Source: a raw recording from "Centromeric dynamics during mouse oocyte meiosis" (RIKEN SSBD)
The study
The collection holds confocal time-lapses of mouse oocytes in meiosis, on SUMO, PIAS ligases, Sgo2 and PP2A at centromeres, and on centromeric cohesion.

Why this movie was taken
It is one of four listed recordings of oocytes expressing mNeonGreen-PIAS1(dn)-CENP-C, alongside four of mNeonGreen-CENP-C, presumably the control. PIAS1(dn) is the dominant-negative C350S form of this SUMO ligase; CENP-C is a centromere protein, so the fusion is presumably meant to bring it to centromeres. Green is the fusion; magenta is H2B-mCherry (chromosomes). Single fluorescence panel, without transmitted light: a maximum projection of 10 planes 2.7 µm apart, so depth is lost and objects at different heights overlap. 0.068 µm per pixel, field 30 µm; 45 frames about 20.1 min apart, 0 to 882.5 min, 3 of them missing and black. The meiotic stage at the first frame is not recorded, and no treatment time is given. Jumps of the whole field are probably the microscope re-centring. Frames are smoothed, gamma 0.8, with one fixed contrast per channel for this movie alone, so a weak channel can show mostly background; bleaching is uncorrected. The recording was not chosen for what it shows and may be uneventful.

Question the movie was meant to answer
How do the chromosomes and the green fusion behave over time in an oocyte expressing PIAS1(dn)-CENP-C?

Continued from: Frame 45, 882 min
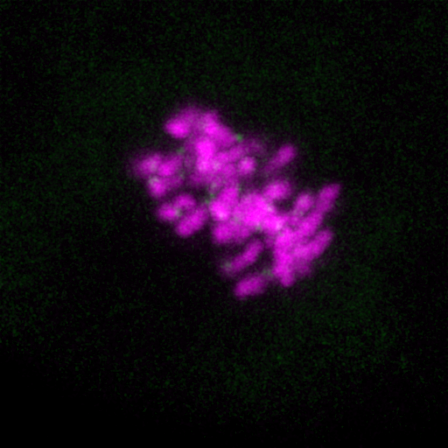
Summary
Bivalents are homologues held by crossovers and arm cohesin. Kinetochore pulling aligns them; cleavage of arm cohesin releases them, while protected centromeric cohesin should hold sisters until anaphase II. This oocyte began in prophase I, with diffuse chromatin around probable nucleoli and most fusion outside the nucleus, and condensed its bivalents by 40 min. They scattered, then formed a belt-like ring with centromeres inward (120–140 min), before slender, probably bioriented bivalents built a central column (160–241 min). Strays were repeatedly lost and recaptured until about 381 min. Between 401 and 421 min homologues separated in anaphase I, without visible laggards, and one set probably entered a polar body.

The retained set clumped at 441 min and reopened by 481 min into a prometaphase II-like group. It then scattered and regrouped for hours, with more small bodies than 20 dyads predict. By 882 min many rods lay parallel in a ragged band, with no anaphase II evident. The spindle was unlabelled throughout, so its behaviour is inferred.

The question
The movie answers this partly. The fusion was mostly kept out of the nucleus at 0 min, coated arms and centromeres once the nucleus broke down (40–80 min), then drained from the arms continuously through meiosis I while centromeric foci persisted. It briefly returned along the chromatin after anaphase I (441–461 min), left again by 501 min, and was faint but centromeric at 882 min; bleaching contributes to the late dimness. Chromosomes completed meiosis I despite unstable alignment (241–381 min); controls also show strays, so this is not clearly an effect of the construct. Meiosis II alignment was poor (501–842 min), with about 27–33 bodies, mostly with one visible focus each. A CENP-C-only oocyte at its comparable ring stage had about 21 bodies with two foci each, and two CENP-C-only oocytes formed a band or plate within about four hours. Early sister separation is therefore likely here, and a second PIAS1(dn) oocyte was similarly ragged. Overlap, splayed arms and the small number of oocytes keep the cause unproven.

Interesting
First, sister cohesion probably fails around or after anaphase I, as isolated small bodies appear from 501 min while some apparent dyads persist. Losing Sgo2 gives correct meiosis I but sisters that fall apart at anaphase I (PMC5612927), so weakened protection is one candidate; confidence is moderate. Chromosome spreads counting centromere pairs, with Rec8, Sgo2 and PP2A staining, in both constructs would test it.

Second, the fusion coats chromosome arms twice, after nuclear breakdown and again just after anaphase I, and leaves both times. CENP-C alone does the same, so PIAS1 is not needed for it. Cdk1 activity is low or still rising at both moments and may release CENP-C from arms as it climbs; the pattern is clear, the cause is a guess. Brief Cdk1 inhibition in metaphase, or FRAP at each stage, would test it.

Third, the probable polar-body chromatin lined a hollow shell at 461 min, yet chromosome-like bodies appeared there between 501 and 602 min. It may have briefly formed a nucleus and recondensed, but it left view in between, so confidence is low. Following a lamin or nuclear-import reporter with a membrane label would test this.

